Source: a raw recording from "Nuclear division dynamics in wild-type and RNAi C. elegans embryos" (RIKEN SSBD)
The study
A collection of 3D time-lapse recordings of early C. elegans embryos, either wild type (N2) or with one gene silenced by RNAi, made to measure nuclear division dynamics.

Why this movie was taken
It is one recording of many, not chosen for what it shows, and may be uneventful. The embryo was filmed after RNAi of mcm-5 (R10E4.4), a gene encoding a subunit of the MCM2-7 DNA replication helicase. Imaging is label-free DIC: there is no fluorescent marker, and contrast comes from refractive-index differences. The six panels (three columns, two rows) are six focal planes of the same embryo, 3.5 µm apart, in reading order, so a nucleus can pass from one panel to the next and one object may appear in neighbouring panels. Scale 0.158 µm per pixel; no scale bar or clock is visible in the frames shown. 180 frames, 40 s apart, 0 to 119.3 min; time zero is the start of the recording, and time since fertilisation is not recorded. Anterior is not marked. Each frame was shrunk and divided by its median brightness, so overall brightness changes over time are not meaningful. 29 frames are missing and black; these gaps are not biological. No matched control is shown in this file.

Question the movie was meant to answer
When, where and in what order do nuclei and cells divide in an early embryo with mcm-5 silenced, and do these divisions differ from wild type?

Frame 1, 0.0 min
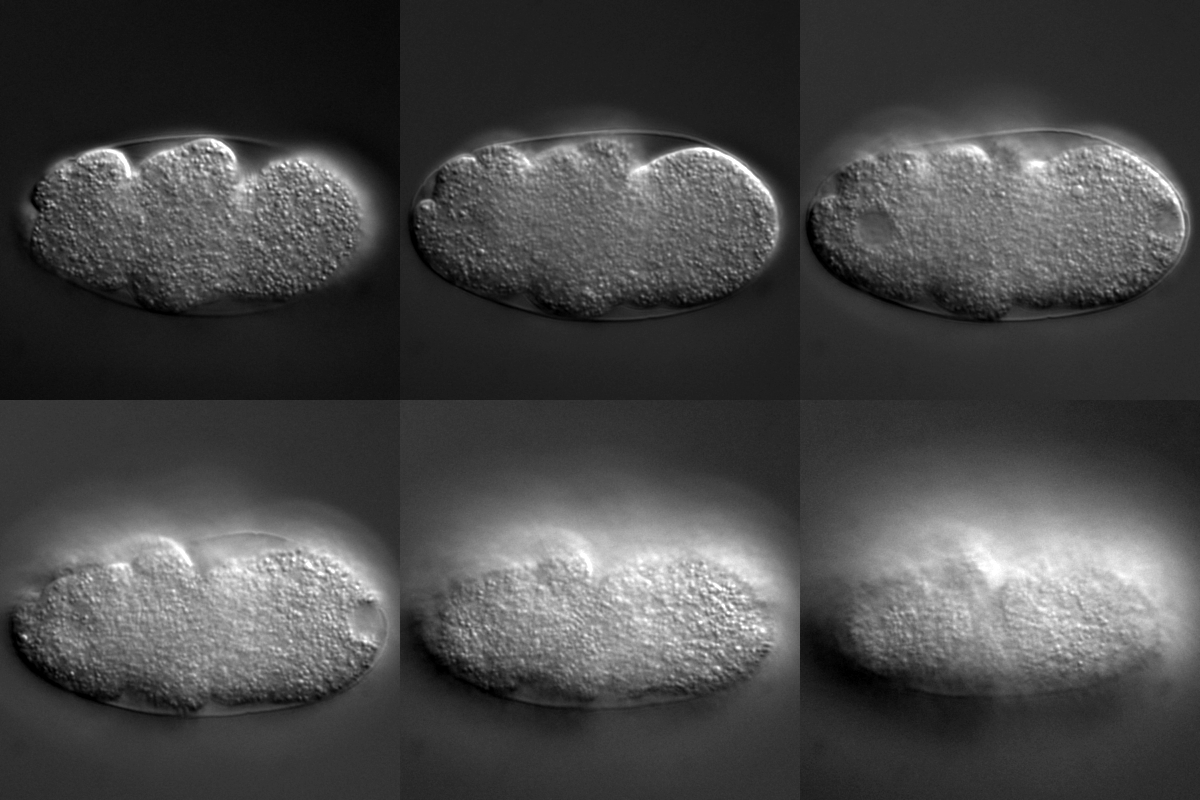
This is a one-cell C. elegans embryo, probably approaching or at pseudocleavage, with its two parental genomes still apart. Yolk granules give the cytoplasm its DIC texture, and nuclei appear as smooth, granule-free areas. A pronucleus lies near one end, while a clear area pressed against the opposite cortex is probably the second. Deep cortical indentations ruffle the first end and the middle, but the other end is smooth. Normally, sperm centrosomes trigger polarity: actomyosin contractility withdraws toward the anterior, leaving a smooth posterior cortex around the sperm pronucleus. By that logic the ruffled end is anterior and holds the oocyte pronucleus; a small bump there may be a polar body. The deep folds are not cytokinesis, as no spindle is visible and cytoplasm is continuous between them.

In wild type, the pronuclei replicate their DNA, meet, centre and enter mitosis; the zygote then divides into a larger AB and a smaller P1, and AB divides first. MCM-5 belongs to the helicase that is loaded at origins and unwinds DNA. Its depletion could leave DNA under-replicated, delaying mitosis through the checkpoint, especially in P1, or causing faulty segregation. Polarisation looks under way, but no replication defect can yet be judged.

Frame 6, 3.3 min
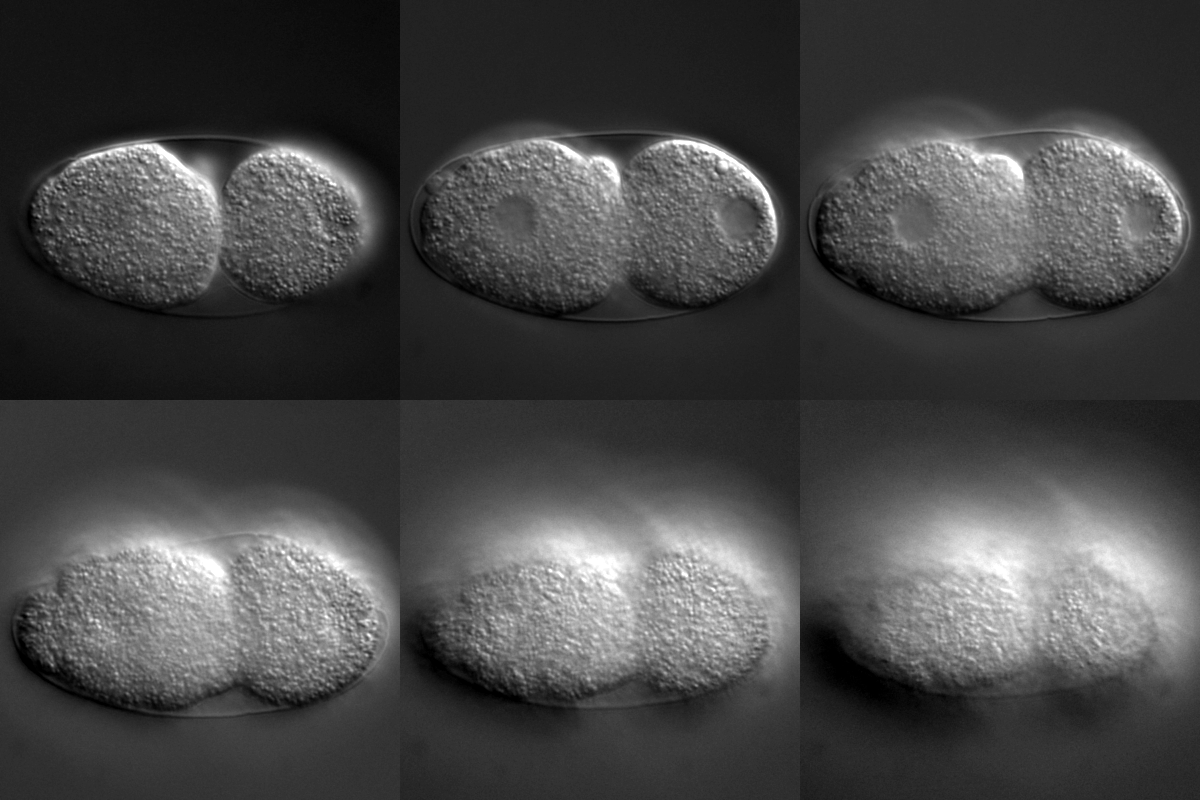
The zygote is gathering its cortical contractility into one deep pseudocleavage furrow while the oocyte pronucleus starts toward its partner. From about 1.3 min the many anterior folds smooth out and one constriction deepens around the middle, with a smooth bulge of cortex beside it. The furrow seems to cut right through in the shallowest plane, but granular cytoplasm still appears continuous deeper down. This is probably not cytokinesis: two intact nuclei were present before the furrow deepened and no spindle has appeared. If so, the furrow should relax.

The anterior pronucleus has moved well inward, probably pulled by dynein along microtubules from the sperm centrosomes. The posterior nucleus, now rounder and clearer, stays beside its cortex, which supports calling it the sperm pronucleus.

Polarisation and pronuclear swelling therefore proceed after mcm-5 RNAi. Neither shows that replication is complete; the timing of mitosis and chromosome segregation will be the better test.

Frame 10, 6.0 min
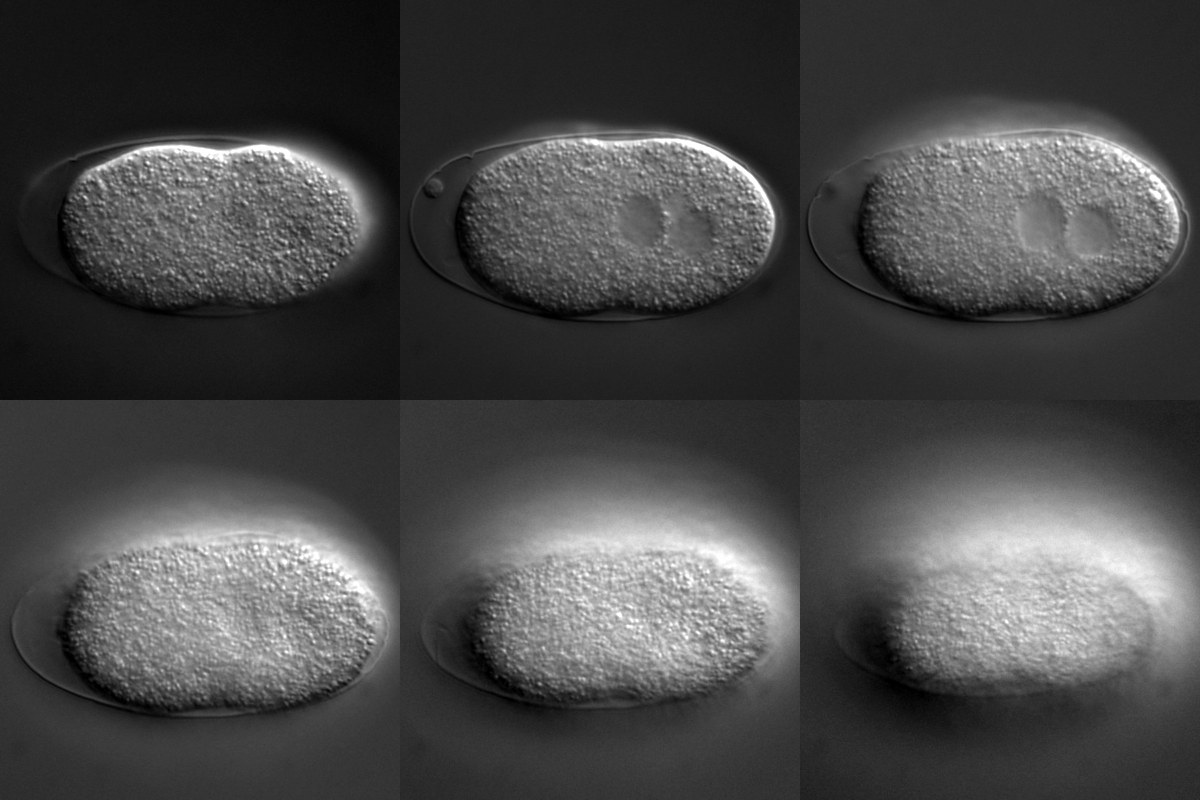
The pronuclei have almost met, as the zygote's pseudocleavage furrow relaxes. Since 3.3 min the oocyte pronucleus has moved about 19 µm toward the posterior, some 6 µm in the first 1.3 min and then 14 µm in the next 1.3 min, passing through the furrow region. The sperm pronucleus leaves its cortex and covers only about 7 µm. In wild type, dynein carries the oocyte pronucleus along microtubules from the sperm centrosomes, so it probably speeds up as it reaches denser parts of that aster. By 6.0 min the two lie side by side in the posterior half, the usual meeting place, with few granules between them.

The furrow shallows from 4.7 min and is only a slight dent by 6.0 min, which confirms pseudocleavage and not cytokinesis. As the zygote rounds up, it draws away from the anterior eggshell; the small body left there is probably a polar body, supporting the assigned axis.

Microtubule- and cortex-driven steps thus look normal after mcm-5 RNAi. Both nuclei remain intact, so replication is still untested.

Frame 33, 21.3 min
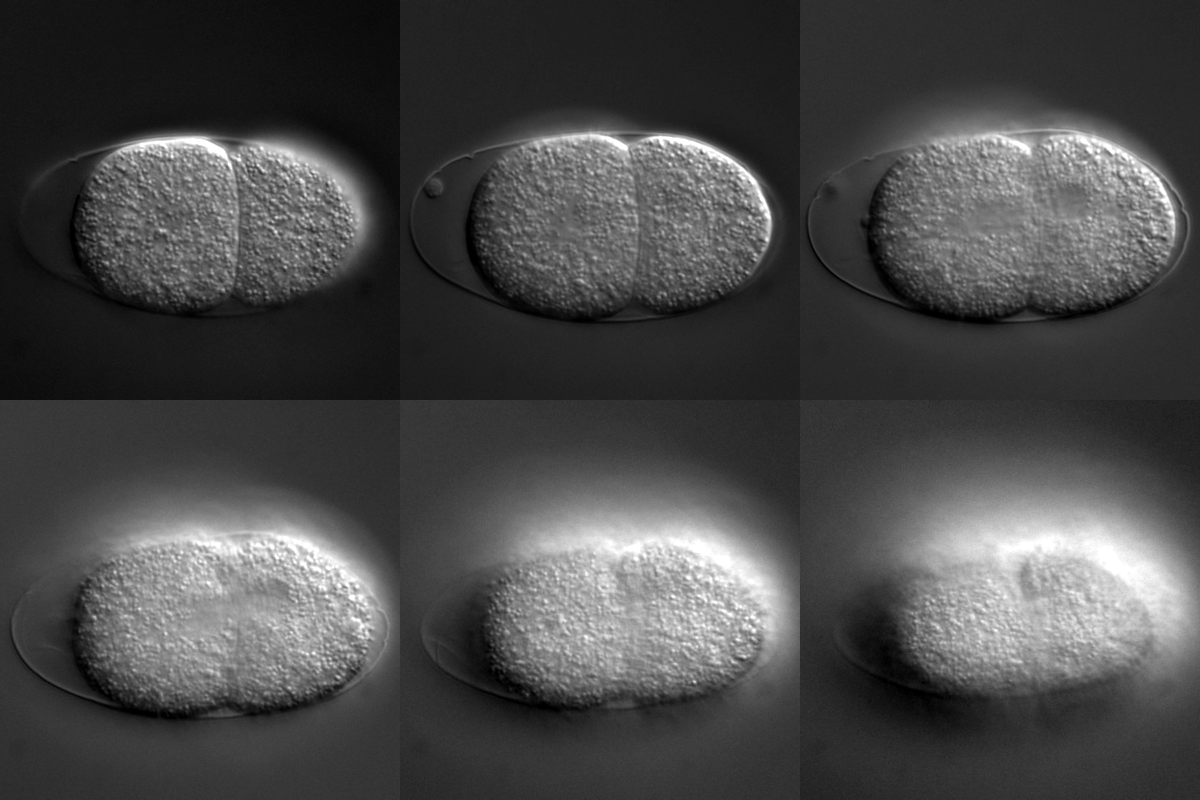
The zygote has completed an asymmetric first division, but its daughters do not show crisp, round interphase nuclei. By 8.7 min the pronuclear pair has centred and turned to lie across the long axis. Dynein pulling on the centrosomal asters would do this, aligning the future spindle with anterior-posterior. The nuclear outlines are gone by 11.3 min, and a granule-free spindle zone lengthens along the axis by 13.3 min. Cytokinesis starts near 14.7 min and separates a larger AB from a smaller P1 by 16.0 min, so polarity and spindle displacement work.

From about 18 to 21.3 min, irregular clear patches face each other across the new AB-P1 boundary in middle planes. In wild-type embryos of this dataset, both daughters have round nuclei set back from the boundary by about 7 min after the furrow starts. Here the patches probably mark poorly re-formed nuclei or chromatin held near the midzone; depleting another helicase subunit, MCM-7, leaves massive anaphase bridges that cytokinesis cuts across (PMC4521082). DIC cannot show DNA, so this remains an inference. A still deeper clear patch at the edge of P1 may only be granule-free cortex.

Any replication defect did not block the first mitosis, though a modest delay is possible: cleavage follows pronuclear meeting by about 8 min, against 5 min in one wild-type recording.

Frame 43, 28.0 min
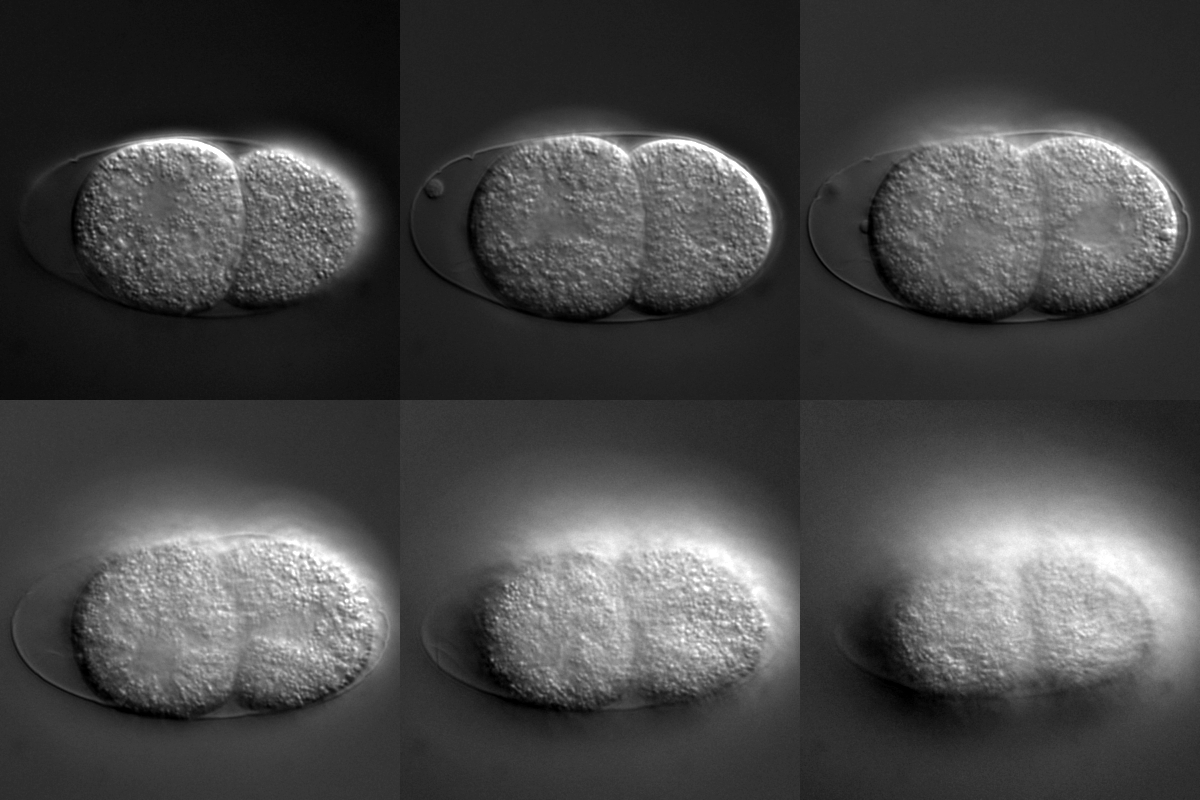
Both daughters are organising their centres for the next division, yet neither shows a crisp, round nucleus. From 22.7 min AB gathers a granule-free zone near its centre in shallow planes, and by 23.3 min yolk granules line up radially around it, as they do when astral microtubules exclude and align them. By 28.0 min AB has clear areas at several depths, which suggests a spindle or centrosome pair tilted through the focal planes. P1's clear zone leaves the AB boundary and is drawn out roughly along the anterior-posterior axis by 23-24 min, then changes little. It may be a misshapen nucleus with a centrosome at each end, on P1's usual axis; a mitotic spindle is not yet evident.

AB also rounds up and its boundary bulges into P1, probably from mitotic cortical tension. Neither cell has a cleavage furrow, so their order remains undecided.

The centrosome cycle seems to continue despite poor nuclear re-formation, which fits defective replication or segregation but does not prove it. The patches moving away from the boundary does not exclude chromatin bridges, because thin trailing strands would be invisible in DIC.

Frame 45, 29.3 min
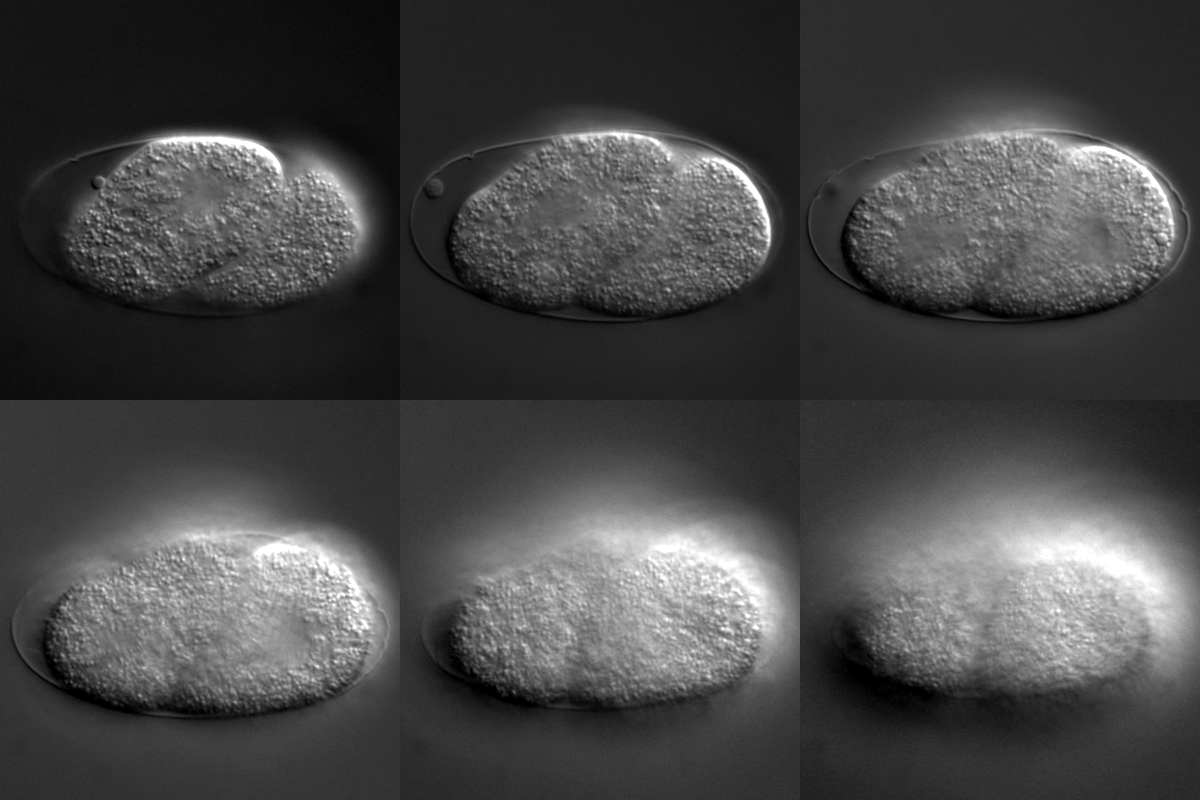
AB is probably in anaphase, elongating so forcefully that it skews the whole two-cell embryo. Its anterior end pushes about 4 µm into the empty space inside the eggshell, while its other end slides over one flank of P1. P1 shifts forward along the opposite flank, so the AB-P1 boundary turns from transverse to strongly oblique. In wild type, AB's spindle starts across the long axis, and its elongation within the confining shell forces a similar skew.

AB's clear areas now lie toward the posterior in shallow planes and toward the anterior in deeper ones, as expected for the poles of a tilted spindle. P1 keeps its clear zone and shows no comparable elongation, so AB appears to lead, the normal order. Neither cell has an unmistakable cleavage furrow.

AB therefore seems to have passed its mitotic checkpoints despite the poor nuclei. This argues against a lasting arrest in AB, but says nothing about whether its DNA separates cleanly.

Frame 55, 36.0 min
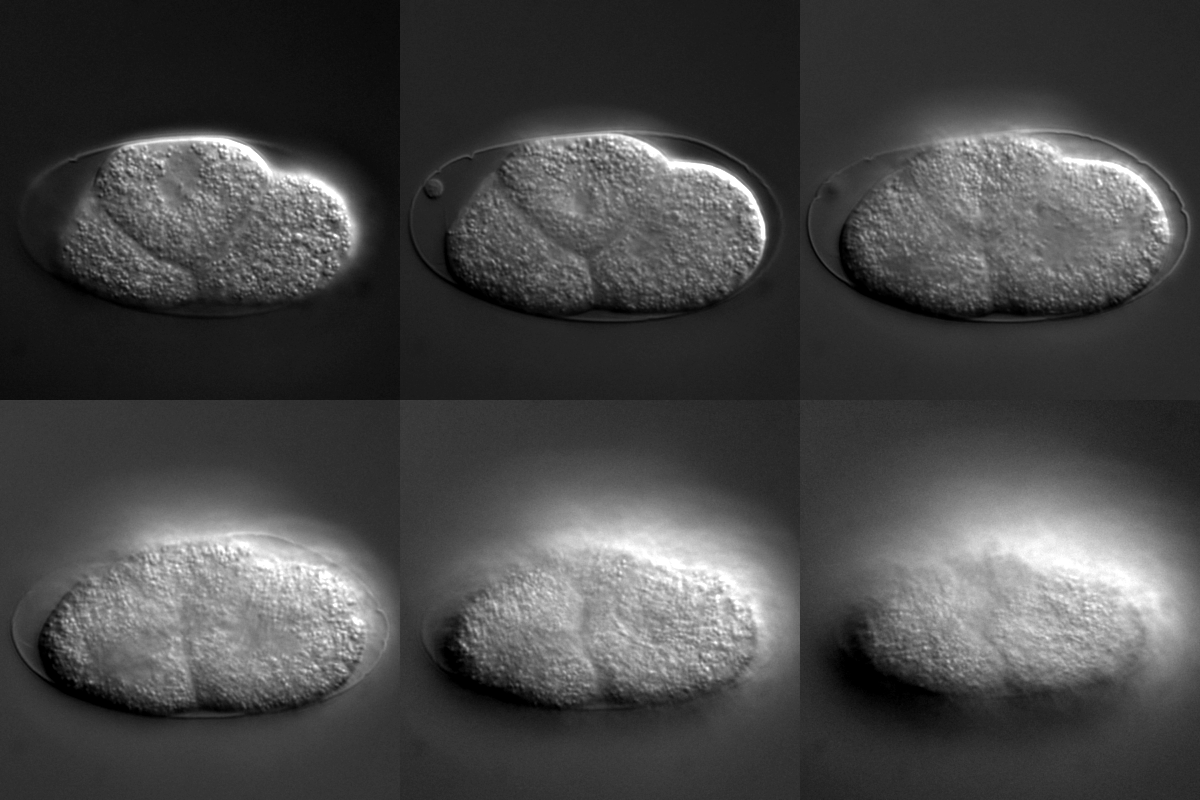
AB has cleaved in two, while P1 remains undivided. By 30.7 min the two-cell arrangement has given way to ABa at the anterior and a newly rounded ABp lying over the ABa-P1 junction in the shallow planes, which confirms the earlier anaphase reading. The furrow cut through quickly, within about 1.4 min. It comes some 15 min after the zygote's furrow, against about 14-15 min in two wild-type recordings, so AB's cycle is near normal. ABp is rounded at 30.7 min, then flattens against its neighbours as mitotic cortical tension relaxes and cell contacts probably spread. By 36.0 min the three cells fit closely together, with ABa still meeting P1 beneath ABp.

P1 keeps a clear, somewhat elongated zone in middle planes but shows no definite furrow more than 5 min after AB divided. In those wild-type embryos it follows within about 2-3 min, so P1 is delayed. Replication stress is known to delay P1 more than AB, through the ATL-1/CHK-1 checkpoint (PMC5058509), although nothing here reports checkpoint activity.

ABa and ABp contain irregular clear patches and no crisp round nuclei, so furrow ingression succeeds while nuclear re-formation, and possibly DNA segregation, appears faulty.

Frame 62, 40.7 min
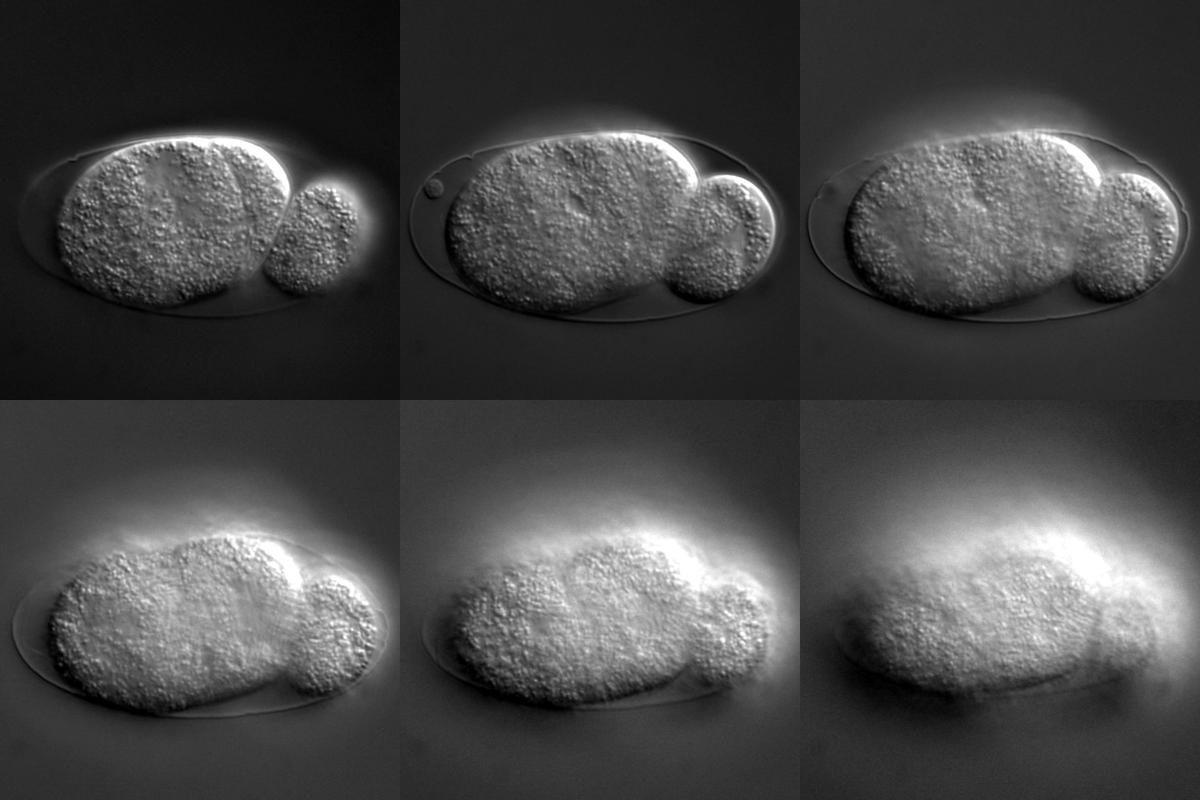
P1 divides unequally, setting aside a small posterior P2, while the boundaries between its other daughter, EMS, and the two AB daughters become hard to find. At 37.3 min a deep furrow constricts posterior P1, and by 39.3 min P2 is rounded and outlined in every plane. P1 therefore cleaves about 7 min after AB, clearly later than the 2-3 min in wild type; a second mcm-5 embryo shows a similar lag of about 7-8 min. The unequal cleavage suggests that P1's polarity persists.

The ABa-ABp boundary is still sharp in the shallowest plane at 38.0 min but gone there by 39.3 min. At depth the ABa-EMS boundary is traceable to about 40 min and only faint at 40.7 min, when shallower planes show continuous granules within one smooth outline. Tilted membranes could hide some contacts. Wild-type embryos at the matching stage, however, keep sharp contacts and round nuclei, so partial merging is favoured. Chromatin bridges could have blocked abscission and let furrows reopen; membrane rupture or imaging damage are alternatives. The second mcm-5 embryo keeps four outlined cells at this stage, so merging is not a constant result of the RNAi. The mass still shows no crisp nuclei.

